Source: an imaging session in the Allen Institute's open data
# A drifting scene sets a mouse walking, and its VIP cells respond differently in each visual area

This mouse had no task and earned no reward. Yet when a wide field of dots slid past it from back to front, it started walking, two times in three. When the same dots slid from front to back, it almost never did.

That matters for the neurons recorded here, the VIP interneurons of visual cortex, because they respond both to what an animal sees and to how roused it is. In this session, visual motion controlled both inputs at once. In two higher visual areas, VIP cells favoured the direction that moved the mouse, even when it took no step. In primary visual cortex, a third of the VIP cells signalled something the mouse's feet ignored: a small patch of dots moving against its background.

## The circuit and the experiment

VIP cells are inhibitory neurons named for the vasoactive intestinal peptide they make. Other work has shown that they mainly inhibit somatostatin interneurons, which in turn inhibit both pyramidal cells and the VIP cells themselves (Pfeffer et al., 2013). Active VIP cells can therefore release nearby pyramidal cells from inhibition. Locomotion excites them, partly through acetylcholine from the basal forebrain (Fu et al., 2014).

The mouse was a five-month-old male, head-fixed on a freely turning wheel. Two-photon imaging followed calcium in 142 active VIP cells for 69 minutes, at two depths in each of four areas, between 97 and 227 µm below the surface. There were 33 cells in primary visual cortex (V1), 33 in the anteromedial area (AM), 38 in the anterolateral area (AL) and 38 in the rostrolateral area (RL). Cells visible at both depths count once.

The mouse saw small grating patches, two minutes each of full-screen gratings, grey screen and black screen, and then 2,024 one-second trials of bright dots on black. The dots filled a wide field, or a small central disc, or both with different directions. Direction names assume the usual placement of the screen beside the right eye.

The four groups of cells watched different parts of that screen. Receptive fields in V1 (found in about half the cells) clustered near the disc. Those in AM (27 cells) and AL (36) lay mostly 30 to 40° towards the rear. Only a few RL cells had one, low and towards the front. Differences between areas may therefore partly reflect position in the visual field.

Responses below are percentage changes in fluorescence (ΔF/F), averaged over the stimulus. A cell "prefers" a stimulus if the difference passes a test that chance would pass once in a hundred times.

## 1. Back-to-front flow starts the mouse walking

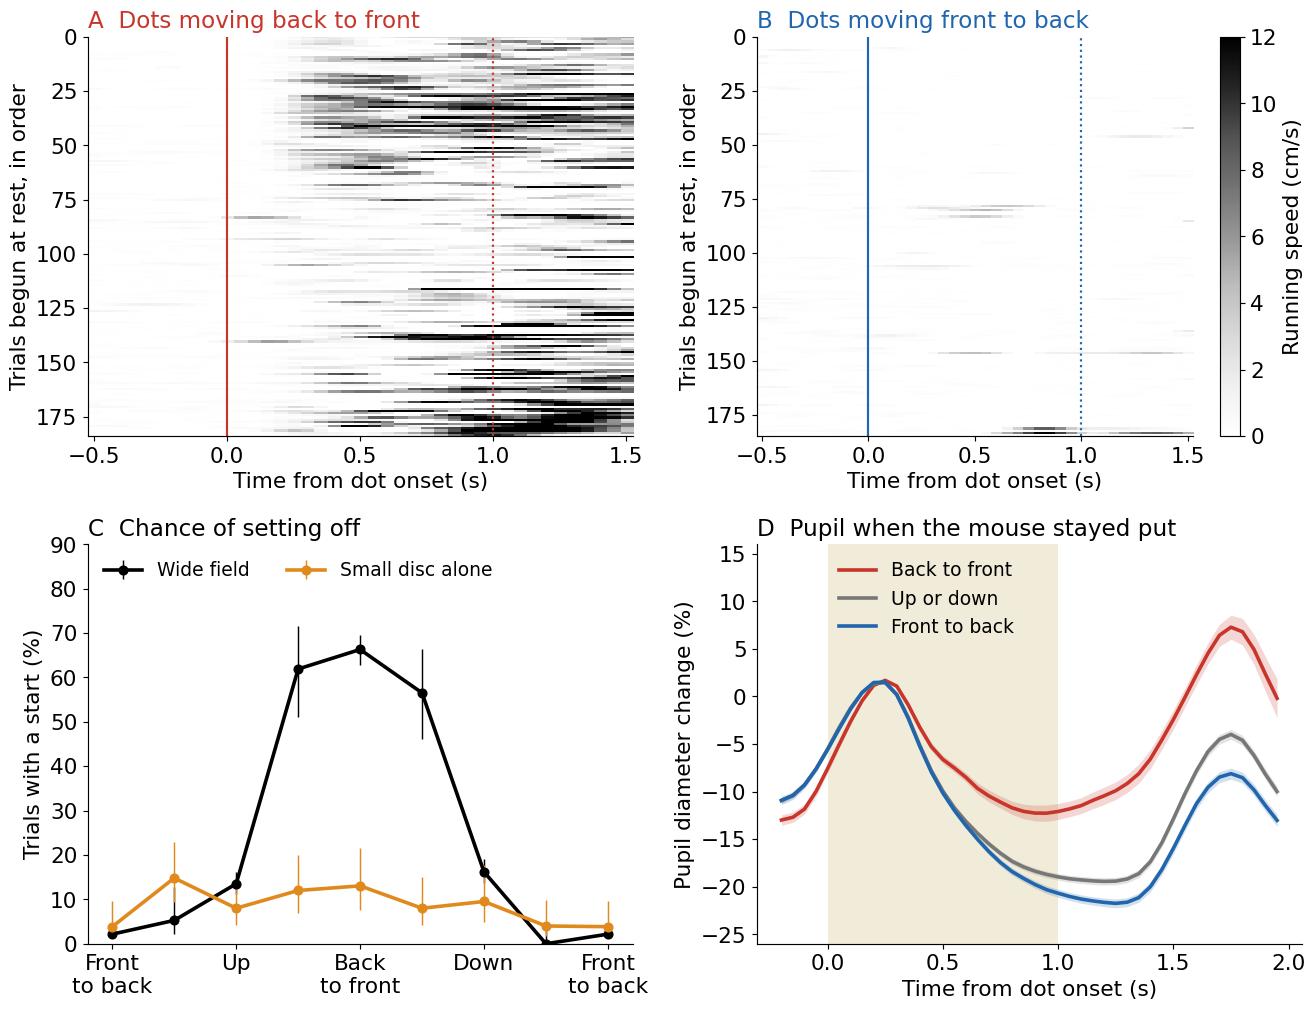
From rest, the mouse set off on 122 of 184 trials of back-to-front flow (66%) and on 4 of 185 front-to-back trials (2%). Upward and downward flow lay between, at 14% and 16%. The two diagonals with a forward component worked nearly as well as the horizontal, at 62% and 57%. Back-to-front flow also kept a moving mouse going. It stopped on only 6% of those trials, against 25% with the disc alone and 32% with front-to-back flow.

The typical start came 0.45 s after the dots appeared, and the quickest tenth came within about 0.25 s. The mouse reached about 11 cm/s and covered some 4 cm before the next trial. The reaction waxed and waned but did not wear out, occurring on 84%, 45%, 61% and 83% of trials in successive quarters of the 51 minutes.

It needed a large stimulus but not a clean one. With only 60% of the dots moving together, starts were as common as with all of them (67% and 65%). A back-to-front disc alone produced just 3 starts in 23 trials.

Even on the 35 back-to-front trials when the mouse stayed put, its pupil reacted. The bright dots constricted it each time, but it rebounded to 5% above its earlier peak. After front-to-back flow it stayed 9% below. Those 35 trials began with a smaller pupil, but a gap of 11 points remained at equal starting size.

Back-to-front flow is what an animal sees when it slips backwards, and it drives forward locomotion in many species, including larval zebrafish (Portugues et al., 2015). A position-holding reflex of this kind is the likeliest explanation here. Alarm at something overtaking from behind would also fit. Nothing in the recording shows that cortex causes the reaction.

## 2. VIP cells in AM and RL favour the flow that moves the mouse

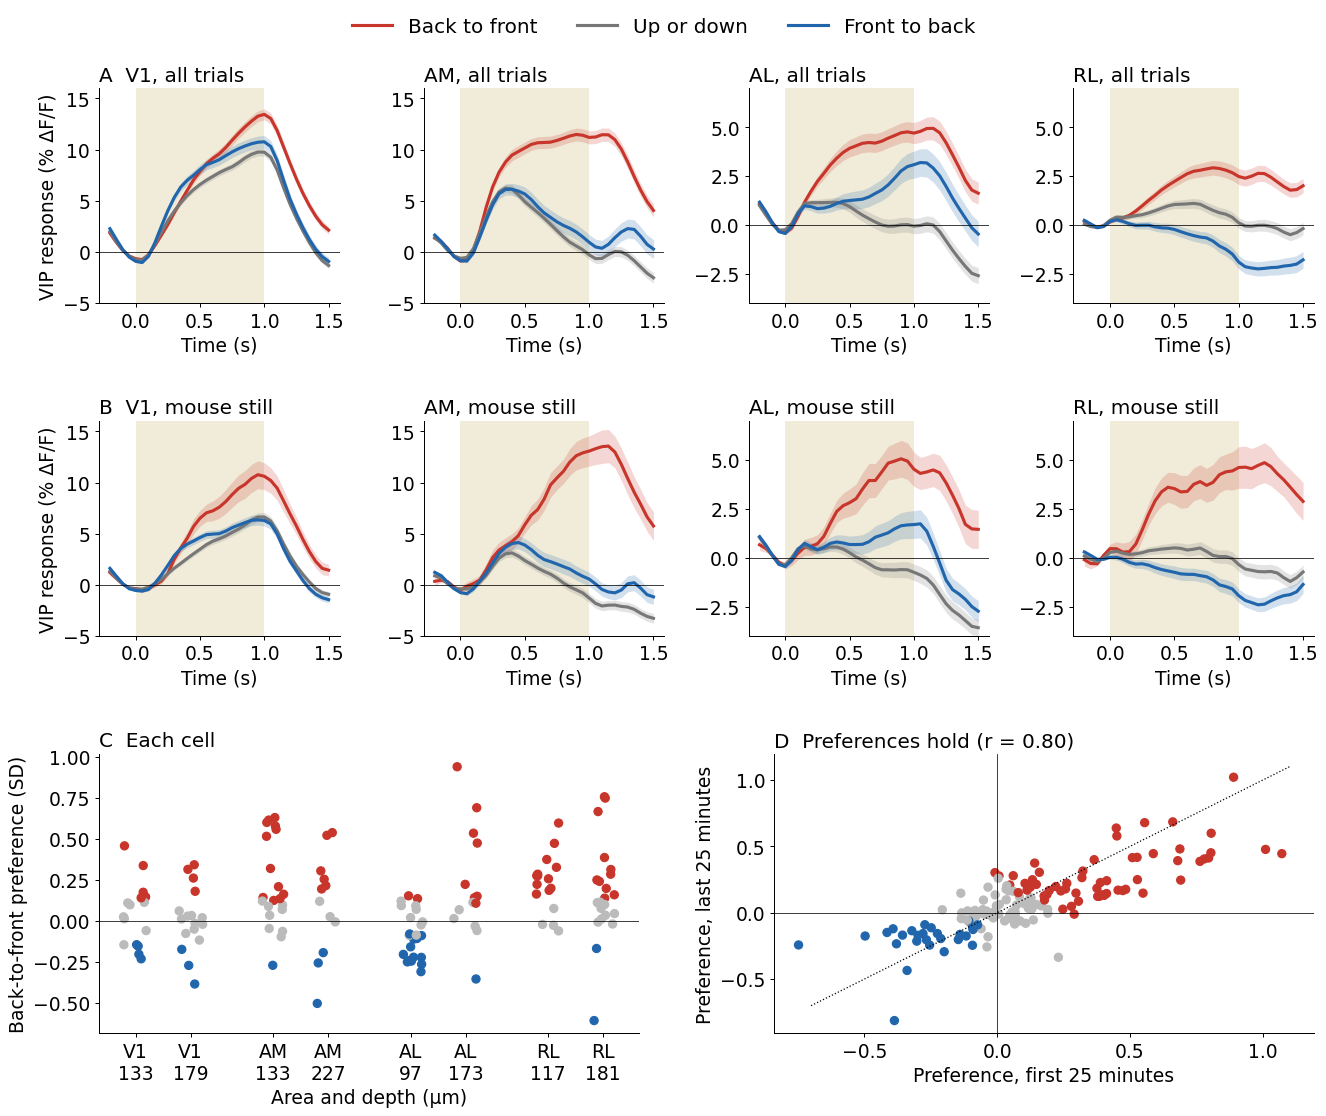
Across the four areas, 60 cells preferred back-to-front flow and 27 preferred front-to-back. With the trials misaligned, about one cell showed a preference. The imbalance came from AM (18 cells against 4) and RL (23 against 2). In panels C and D, red and blue mark these two kinds of cell, with preference scaled by each cell's own variability (SD).

AM cells answered both horizontal directions, and vertical flow too, with a quick rise over the first 0.4 s. Only back-to-front flow sustained it, giving a mean response of 9.9% against 3.7% for the opposite direction. RL cells were pushed both ways, rising 2.2% with back-to-front flow and falling 0.7% with front-to-back.

The steps themselves did not produce this. AM cells responded by 8.0% when the mouse stayed still through back-to-front flow, and by 7.1% when it set off. RL cells responded by 3.5% and 2.8%. With running and pupil size allowed for, 38 cells in the two areas still preferred back-to-front flow, and most did so with eye movements allowed for as well. Glow from surrounding tissue did not explain the preference, and inactive bright spots in the same images did not share it.

Still, the signal resembles arousal. On 71 trials the mouse set off during other stimuli, and those starts recruited much the same cells that back-to-front flow did (correlation across cells, 0.71). The cells' ordinary coupling to running and pupil could account for about half of the bias in AM and RL and all of the weaker one in AL, though the share is poorly pinned down and may be far smaller. The bias also emerged no earlier than the first trace of movement in the wheel, at about 0.2 s.

The two areas parted when the mouse was already moving faster than about 2 cm/s. AM kept its bias, with a gap between directions of 6.8 percentage points against 5.5 from rest. RL lost it, falling from 4.3 points to 0.1.

A reasonable guess is that RL's VIP cells mostly report the change from rest to readiness, which cannot happen in an animal already under way. AM's cells probably also receive direction-selective visual input. Other work finds both areas enriched in neurons selective for whole-field flow (Rasmussen et al., 2021). The wheel would miss a mouse that merely braced itself, so a purely motor contribution remains possible.

## 3. In V1, the favoured direction reverses when the mouse is moving

Averaged over all trials, V1's VIP cells looked indifferent to direction: 8.8% for back-to-front flow and 8.3% for front-to-back. That is surprising, because one direction roused the mouse and these cells followed arousal closely.

The tie hid two opposite preferences. On trials begun at rest, back-to-front flow won, 8.0% to 5.0%, and 18 cells preferred it against one. That is about what their coupling to running and pupil predicts. When the mouse was already moving, front-to-back flow won, 14.0% to 10.3%, and eight cells preferred it against one. It did so even though the mouse ran more slowly on those trials. The reversal appeared in both halves of the dot trials.

The two preferences also differed in timing. In the moving mouse, front-to-back flow already led between 0.15 and 0.35 s, by 7.4% to 4.9%. In the resting mouse, neither direction led reliably that early, and the back-to-front advantage built up later.

V1's VIP cells are known to favour front-to-back motion of faint gratings, the direction that forward running produces (Millman et al., 2020). One guess is that locomotion amplifies a fast visual input with that bias, while in a resting animal the slower arousal caused by the opposite flow dominates.

The front-to-back preference is the less secure of the two. It was seen when the field surrounded a differently moving disc, and the 22 trials of uniform flow in the moving mouse showed no clear difference. It may therefore belong to the surround of these cells' receptive fields, since at the centre they favoured the opposite direction, as the next section shows.

## 4. A third of V1's VIP cells detect motion against the background

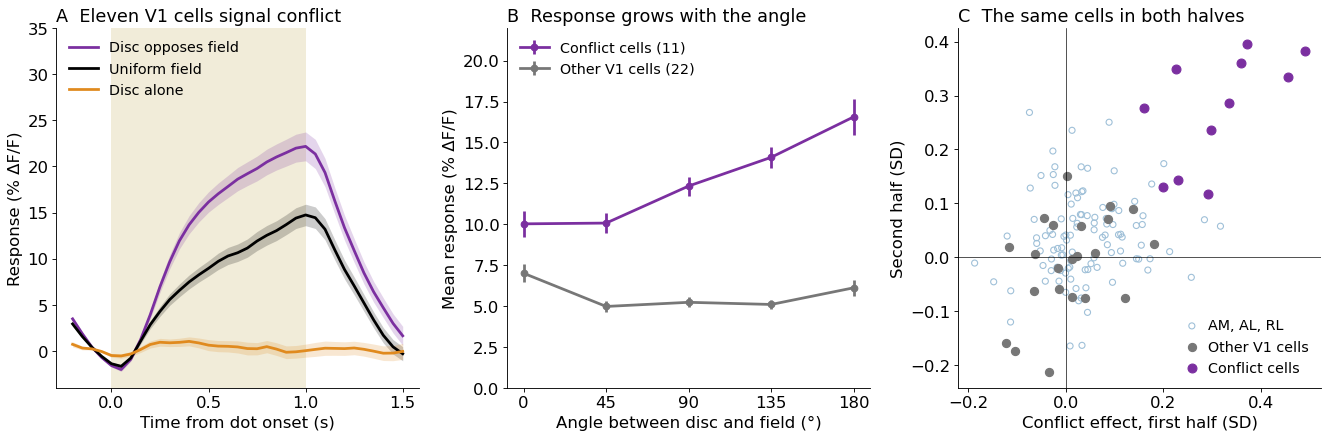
Eleven of the 33 V1 cells responded more strongly the more the disc's direction departed from the field's. These conflict cells responded by 10.0% to a uniform field, 10.1% at a 45° difference, 12.3% at 90°, 14.1% at 135° and 16.6% when the two were opposed. The other 22 cells showed no such rise. The conflict signal appeared about 0.25 s after the dots and was twice as strong with fully coherent dots as with 60% coherence.

The disc alone did almost nothing to the same cells, raising them by 0.5%. Its motion thus mattered mainly as a modifier of the response to the whole scene. The mere presence of a border was not enough, since a disc 45° off the background had one and added nothing.

Conflict sensitivity was a stable trait of particular cells. Those picked out in the first half of the trials rose from 10.8% to 17.1% in the second half, and the strength of the effect across V1 cells correlated at 0.85 between halves. It persisted in the motionless mouse, and conflict changed neither running nor pupil size. No more than 4 of the 109 cells in the other areas showed it. Their receptive fields mostly lay away from the disc, however, so this says little about what those areas can do.

V1 cells also cared about the disc's own direction. Within a vertically moving field, a back-to-front disc drove the population by 10.6%, against 5.9 to 8.0% for the other seven directions. The two effects combined. A back-to-front disc in a front-to-back field doubled the conflict cells' response, from 11.0% to 22.5%. The reverse arrangement barely changed it, from 13.4% to 14.5%.

With gratings, VIP cells are known to respond more when centre and surround differ, and to relieve pyramidal cells of somatostatin inhibition as they do so (Keller et al., 2020). The same loop probably operates here on direction of motion. Uniform flow would recruit somatostatin cells best, and a disagreeing patch would tip the contest towards VIP cells. The favoured arrangement is what a running mouse would see if something overtook it while the scenery streamed backwards. That the circuit is built for this is a guess.

## 5. Gratings silence V1's VIP cells, even against running

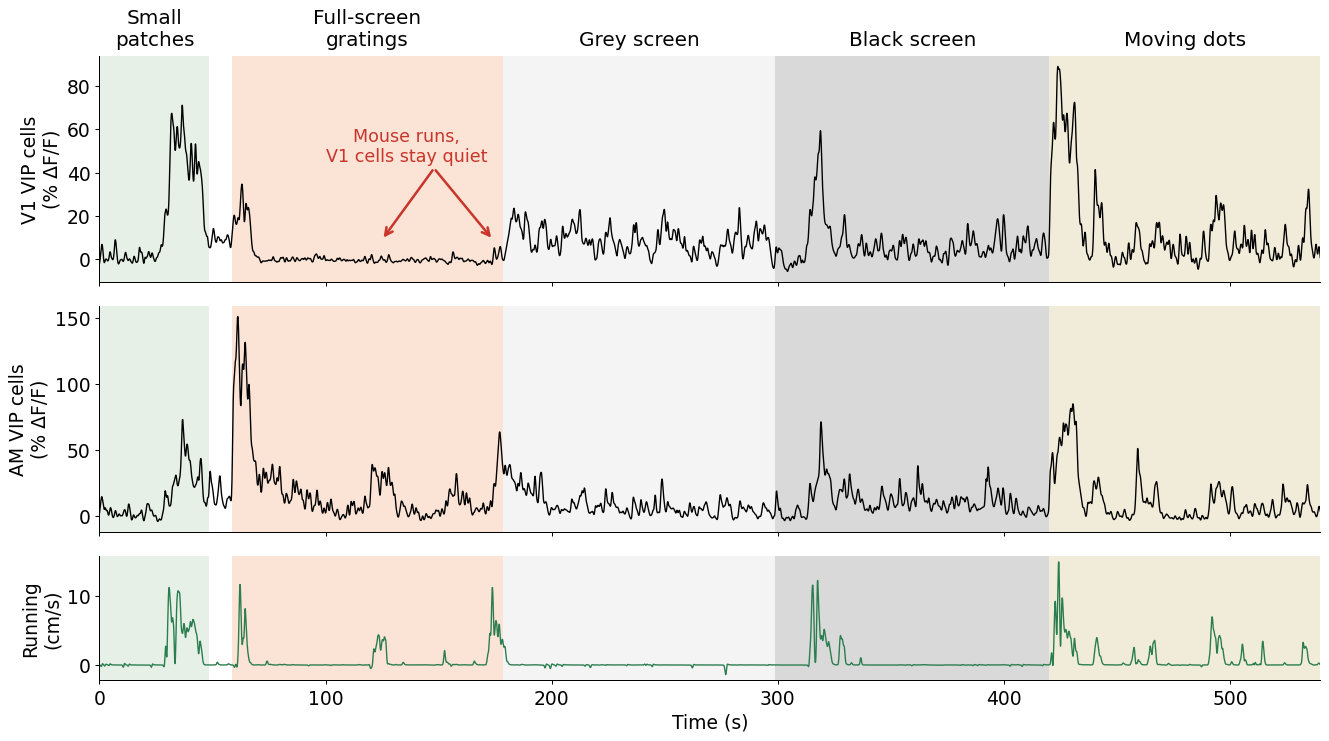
Wide-field dots excited 32 of the 33 V1 cells in the motionless mouse. Dots moving at random worked as well as coherent ones (9.3% and 8.9%). Running more than doubled the response, from 4.7% to 10.7%.

High-contrast gratings did the opposite. In the resting mouse, V1 activity stood 8.9% above baseline on a grey screen but stayed at baseline from about ten seconds into the grating block. Twenty-four cells were reliably lowered and none raised. The half-second gaps between gratings brought almost no recovery, but activity returned within seconds once the block ended.

Such suppression is well known (Millman et al., 2020). What stands out is that in V1 it overrode locomotion. While small patches were on the screen, running lifted V1 cells to 44%, AM cells to 36%, AL cells to 57% and RL cells to 21%. During established grating stimulation, running with an equally wide pupil left V1 cells at 0.2%, while AM cells still reached 27%, AL cells 18% and RL cells 15%.

AL was thus strongly suppressed too, and at rest its activity fell from 12% on grey to 4%. Only V1 was silenced. Gratings also reached AM, where 17 cells dipped with each presentation, but activity there recovered in the gaps.

The running comparison rests on only 14 s, mostly two bouts, at a somewhat slower pace than during the patches. An earlier run, in the first seconds of the block, did lift V1 cells to 24%, so the suppression may take time to build.

Somatostatin cells are the probable cause, since locomotion strengthens their responses to large gratings (Dipoppa et al., 2018). On this reading they can veto the arousal signal in V1, and scattered dots engage them too weakly to do so. The dots also brightened a dark screen, which the gratings did not, so brightness may contribute to the difference.

## 6. Direction preferences are stable, and in AL they change with depth

Each cell's overall preference between the two horizontal flows held through the session, correlating at 0.80 between the first and last 25 minutes. Of 67 cells with a clear preference in the first half, 65 leaned the same way in the second. Strength was less fixed than sign. RL's average bias shrank from 4.1 to 1.7 points. The mouse moved more in the second half, but the bias also halved on trials begun at rest, from 4.8 to 2.5 points. RL's signal therefore faded with time, perhaps through habituation, while AM's did not.

AL's modest average hid two opposed groups. At 97 µm, 13 of 24 cells preferred front-to-back flow, several only weakly, and two preferred back-to-front. At 173 µm, eight of 14 preferred back-to-front flow and one the reverse. The shallow cells' preference runs against the mouse's arousal, which makes a visual origin likely.

Shallow and deep VIP cells may be different subtypes, or may sample different inputs. But no other area showed this reversal, and it comes from one small patch of cortex, so a local cluster could explain it equally well.

## 7. The same partnerships appear with nothing on the screen

During about 200 s of rest before a blank screen, VIP cells still rose and fell together. Pairs within an area correlated at 0.21 on average, and pairs in different areas at 0.10. Within an area, the correlation fell gently with sideways distance, from 0.28 below 75 µm to 0.17 beyond 250 µm. Depth mattered little: 0.23 at the same depth and 0.19 across depths.

Distance did not govern the links between areas. AM and AL, on opposite sides of V1, correlated at 0.21, about as strongly as cells within one area. RL, which borders AL, correlated with the other three at only 0.05 to 0.08. AM and AL watched the same rear part of the screen, so input shared between matching parts of the visual map is one possible cause.

Within an area, pairs that fluctuated together at rest also varied together from trial to trial during the dots, beyond what running and pupil explain (correlation between the two patterns, 0.47). They tended to like the same stimuli as well, though only weakly (0.22). Pairs with the same flow preference correlated at 0.21 at rest, little more than the 0.18 for pairs with opposite preferences.

Common inputs or direct connections could produce these partnerships, and correlations cannot tell the two apart. Shared excitation from local pyramidal cells is one likely source, as VIP cells are known to form cooperative local networks (Karnani et al., 2016).

## What this session adds

In this one mouse, VIP cells shared an arousal signal, but each area combined it with vision in its own way. V1's cells changed their favoured direction when the mouse moved, and gratings could keep them silent through a run. AM's cells held on to one direction of wide-field flow, and RL's followed that direction mainly when it roused a resting animal. Somatostatin and pyramidal cells were not recorded, so the consequences for them remain inferred. The session also shows that passive viewing need not be passive: a VIP cell's direction tuning can partly reflect what that direction makes the animal do.

